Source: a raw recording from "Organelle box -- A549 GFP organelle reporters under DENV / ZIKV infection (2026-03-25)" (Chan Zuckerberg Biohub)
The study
Live A549 human lung adenocarcinoma cells, each well carrying one GFP-tagged organelle marker, were imaged in 3D every 6 h on a spinning-disk confocal in four conditions: two uninfected wells, one with Dengue virus and one with Zika virus. The collection pairs organelle reporters with label-free phase. For this marker there are 17 uninfected, 9 Dengue and 9 Zika fields.

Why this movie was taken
It is one uninfected control field, from well B4, for comparison with the infected wells; it was not chosen for any event. Left: GFP-tagged SLC3A2, a plasma membrane marker, as a maximum projection that may not span the whole cell depth (gamma 0.7, fixed contrast; the brightest parts can saturate). Right: one plane of phase reconstructed from brightfield. 0.353 µm per pixel. Four frames, at 0, 6, 12 and 18 h after the first; cells can move, divide or detach unseen between them. No channel reports infection, and bleaching, drift and focus are uncorrected. Fields of one well may overlap and are not independent replicates.

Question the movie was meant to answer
Without virus, what happens, if anything, to the SLC3A2 signal and to the shape, number and arrangement of the cells over 18 h?

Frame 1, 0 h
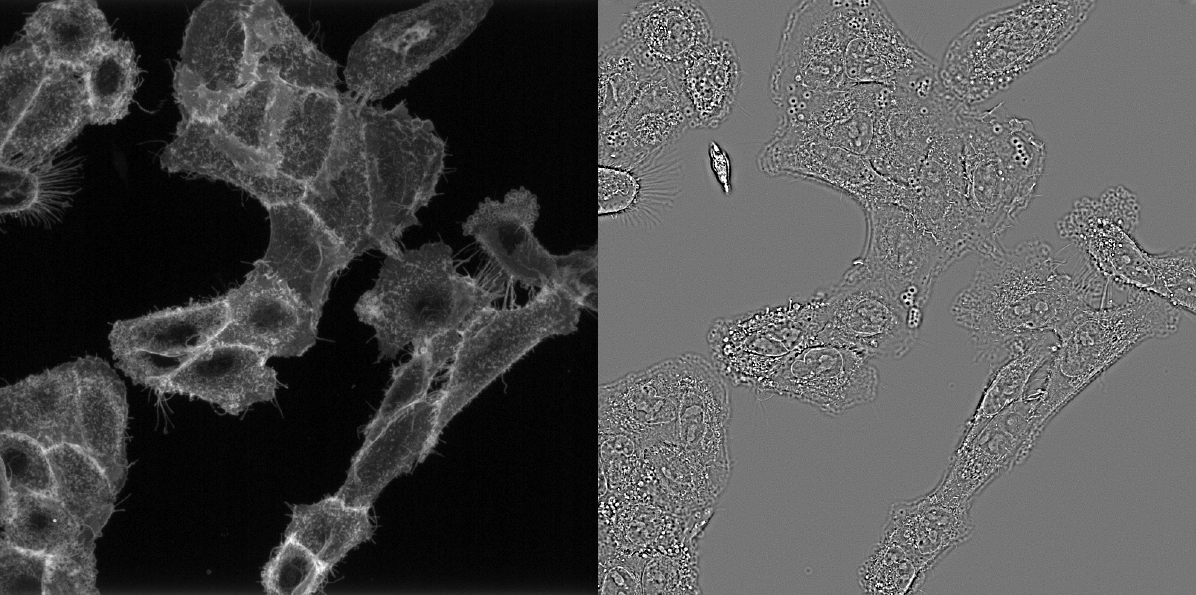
These A549 cells, a lung adenocarcinoma line, grow as flat epithelial islands, and their GFP-tagged SLC3A2 (CD98 heavy chain) outlines the plasma membrane. In other work, this glycoprotein carries amino acid transporters such as LAT1 and xCT to the surface and interacts with integrins, linking nutrient uptake to adhesion and growth [PMC10562705]. This uninfected field asks how much membrane signal, cell shape and cell number change without virus, the baseline for judging Dengue and Zika wells.

The cells are now spread, attached and subconfluent, covering about half the field as several islands and a narrow chain that are apart or touch only through fine processes. SLC3A2 is strongest along cell-cell borders, where two membranes lie together and stand partly upright, so brightness there need not mean enrichment. Short bright flecks over the cell bodies are probably microvilli and small folds; the dark centres fit nuclei without marker, with the membrane above perhaps outside the projection. One elongated cell also shows signal near its nucleus, probably protein in the secretory or endocytic pathway.

Free edges carry filopodia, and thin membrane strands bridge a gap near the chain. One cell there bulges at its free end into a cluster of small SLC3A2-lined blebs while staying spread, probably local blebbing of a moving or retracting margin. A compact cell at the field edge, ringed by long radial fibres, has probably pulled in its margin, through retraction or early mitotic rounding. Phase shows intact nuclei and clusters of vesicles in some cells, with no widespread rounding or blebbing.

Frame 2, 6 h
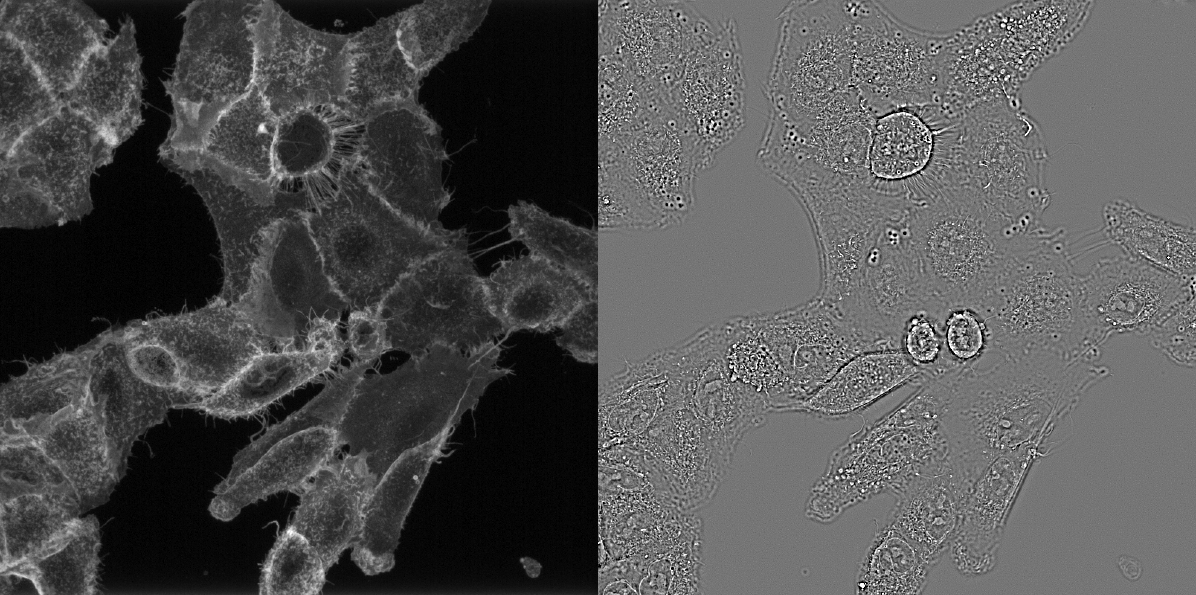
The uninfected cells are still migrating and spreading, and some are probably dividing. The central island, the lower-left island and the chain, which at 0 h were apart or met only through fine processes, now form one loose sheet, and cells cover about 63% of the field instead of 50%. Cells have advanced across bare substrate and formed new borders lined by SLC3A2, although small gaps remain and the chain has loosened into overlapping, elongated cells.

Within the upper island, a cell has rounded up and holds radial retraction fibres. It has probably entered mitosis, when cells typically take apart most focal adhesions but stay tethered by such fibres. Its SLC3A2 forms a ring around a dark interior, supporting a projection that misses the cell's top. Two clearly smaller rounded cells lie side by side where the islands meet, with small blebs on their surfaces. They are probably new daughters, since cells can bleb as they leave mitosis, but the division went unseen and blebbing also fits dying cells.

The compact cell at the field edge is gone and flat cells occupy its place, which fits respreading after mitosis or displacement. Broadly spread cells look dimmer and smoother than compact ones, probably because they have fewer folds and less upright membrane, without needing any loss of SLC3A2.

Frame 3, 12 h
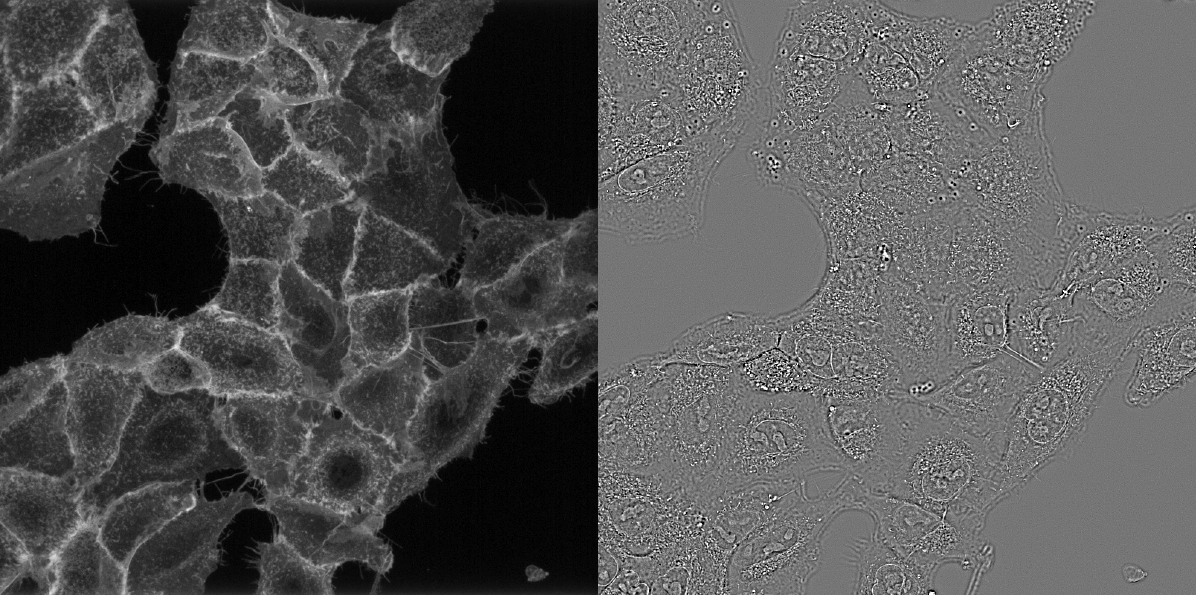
The uninfected cells are joining into a more continuous epithelial sheet, now covering about 73% of the field. The large bay between the lower-left island and the former chain has mostly filled, and the chain's elongated, overlapping cells have given way to broader polygonal ones. The upper-left island has advanced to within a few micrometres of the central one, and filopodia span the gap. Many SLC3A2-lined borders are now straighter and more continuous, probably because neighbours adhere along their length and pull against each other. A brighter border may simply contain more upright, apposed membrane. Straight strands also run from one cell's border across neighbouring membrane, perhaps retraction fibres or late cytokinetic bridges.

The rounded cell and the two compact cells are gone, and flat, attached cells occupy their places. This fits mitotic exit and respreading, but identities cannot be followed across 6 h, and detachment with neighbours closing in would look the same. The upper island contains more, smaller outlines, consistent with division as well as crowding or arrivals. Beside a small vesicle-packed cell, one cell holds two nuclei within a single SLC3A2 outline, perhaps from failed cytokinesis or fusion. Phase shows no clearly rounded cell now and no widespread blebbing. SLC3A2 remains at the surface, with no obvious general loss.

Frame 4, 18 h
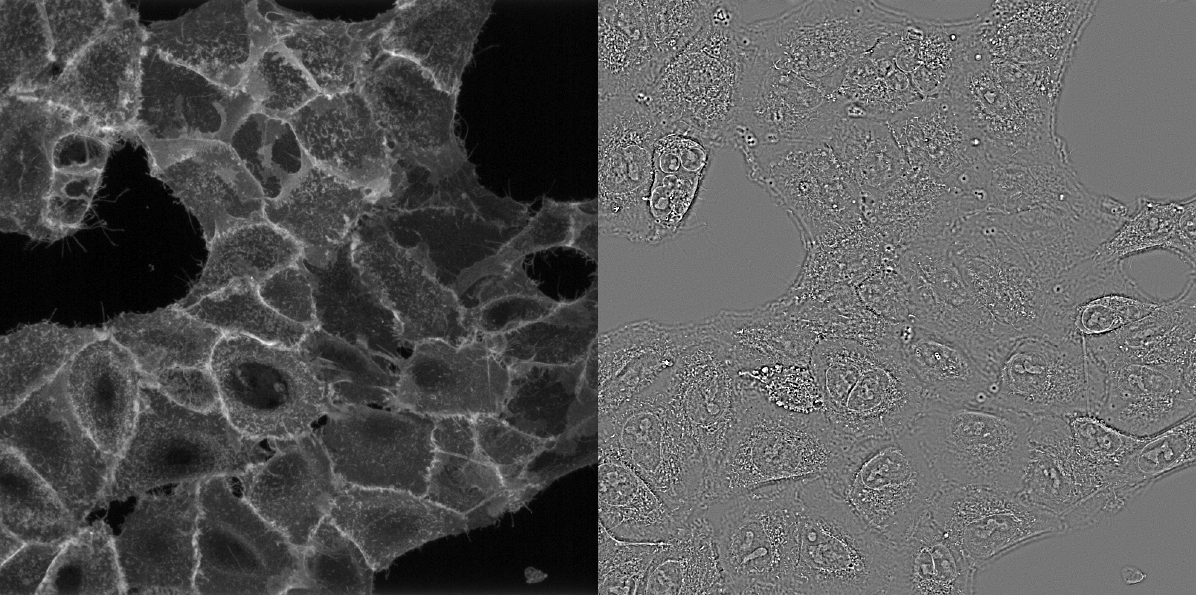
The uninfected sheet keeps growing and spreading, to about 82% of the field, but it rearranges as it packs instead of simply sealing. Cells have advanced over bare substrate along the lower margin and filled the notch there, and the upper-left island now joins the central one, with SLC3A2 lining the new contact. Meanwhile cells have drawn apart at the right edge, leaving a hole of nearly 300 µm² where cells lay at 12 h; its smooth, curved rim suggests membrane under tension. In the upper island some borders have given way to smooth sheets of membrane beside dark patches. The patches keep signal well above bare substrate, so cells still cover them, and neighbours are probably sliding thin lamellae over one another. Straight borders are therefore not permanent.

Two compact, phase-bright cells lie together at the edge of the upper-left island, with a straight SLC3A2 border between them and thin fibres extending outward. They are probably new daughters, though the division was unseen; each seems to hold two rounded nucleus-like bodies, perhaps lobed nuclei. The cell with two nuclei seen at 12 h, probably the same one, is still beside the vesicle-packed cell, so this is unlikely to be a cell caught briefly at the end of division. The vesicle-packed cell may be stressed.

SLC3A2 remains at surfaces and borders, and its average displayed brightness over the cells is within about 5% of that at 0 h. The baseline for the infected wells already includes growth, shape change and cell-to-cell differences in brightness.

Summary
These A549 cells build an epithelial sheet by migrating, spreading, probably dividing, and adhering to one another. SLC3A2 marks the plasma membrane throughout, appearing strongest at cell-cell borders, where two partly upright membranes meet. In other work it supports amino acid transport and interacts with integrins [PMC10562705], which this movie does not test.

At 0 h the cells form islands and a narrow chain that are apart or barely touch. By 6 h the central and lower-left islands and the chain have met in a loose sheet; one rounded cell with retraction fibres is probably mitotic, and two small, blebbed compact cells are probably daughters, though dying cells are not excluded. By 12 h flat cells occupy those places, the sheet has filled most of the bay, and many borders are straighter. By 18 h the upper-left island has joined and the lower margin has advanced, while a hole of nearly 300 µm² has opened near the right edge and smooth, probably overlapping sheets have replaced some borders. A new compact pair probably reflects another division. Growth and contact remodelling therefore proceed together.

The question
The movie answers partly. Without virus, SLC3A2 stays at surfaces and borders at 0, 6, 12 and 18 h, and its average displayed brightness over the cells changes by no more than about 6%, though it differs between cells and appears dimmer in broad, flat ones. Cells change from islands (0 h) to a joined sheet (6 h), take more polygonal shapes (12 h), then keep rearranging (18 h). Their cover rises from about 50% to 63, 73 and 82% of the field. A hand count of outlines gives roughly 34 cells at 0 h and 52 at 18 h, so the area per cell hardly changes and the sheet grows mainly by adding cells, probably through division and migration. No division was seen completed, and arrivals cannot be separated from births. Bleaching, focus and projection depth mean that steady brightness does not measure protein amount. Three other uninfected fields also filled in, but their average brightness rose by 3 to 34%, so one field does not define the baseline, and this movie cannot show any viral effect.

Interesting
1. Straight SLC3A2-positive strands span gaps at 0 and 6 h and cross membrane within the sheet at 12 and 18 h, where phase also shows some of them. They could be retraction fibres, late cytokinetic bridges or tunnelling nanotubes. Their presence is clear; their identity is uncertain. Minute-scale 3D imaging with actin, tubulin and midbody markers would distinguish them.

2. A central cell appears to hold two nuclei within one SLC3A2 outline at both 12 and 18 h, probably the same cell, so the state seems to last hours. Failed cytokinesis, fusion or a deeply lobed nucleus could explain it. I am fairly confident of two nuclei, but not of the cause. A DNA stain, full-depth stacks and lineage tracking would test this.

3. A small, vesicle-packed cell lies in nearly the same place at 6, 12 and 18 h, perhaps the same cell. It could be stressed or storing lipid; lamellar bodies are less likely if this is ordinary short-term culture, since in other work A549 cells showed them after about three weeks but not at 11 days [PMC5085087]. Both identity and cause are tentative. Continuous tracking with lipid, lysosome and caspase reporters would separate these.

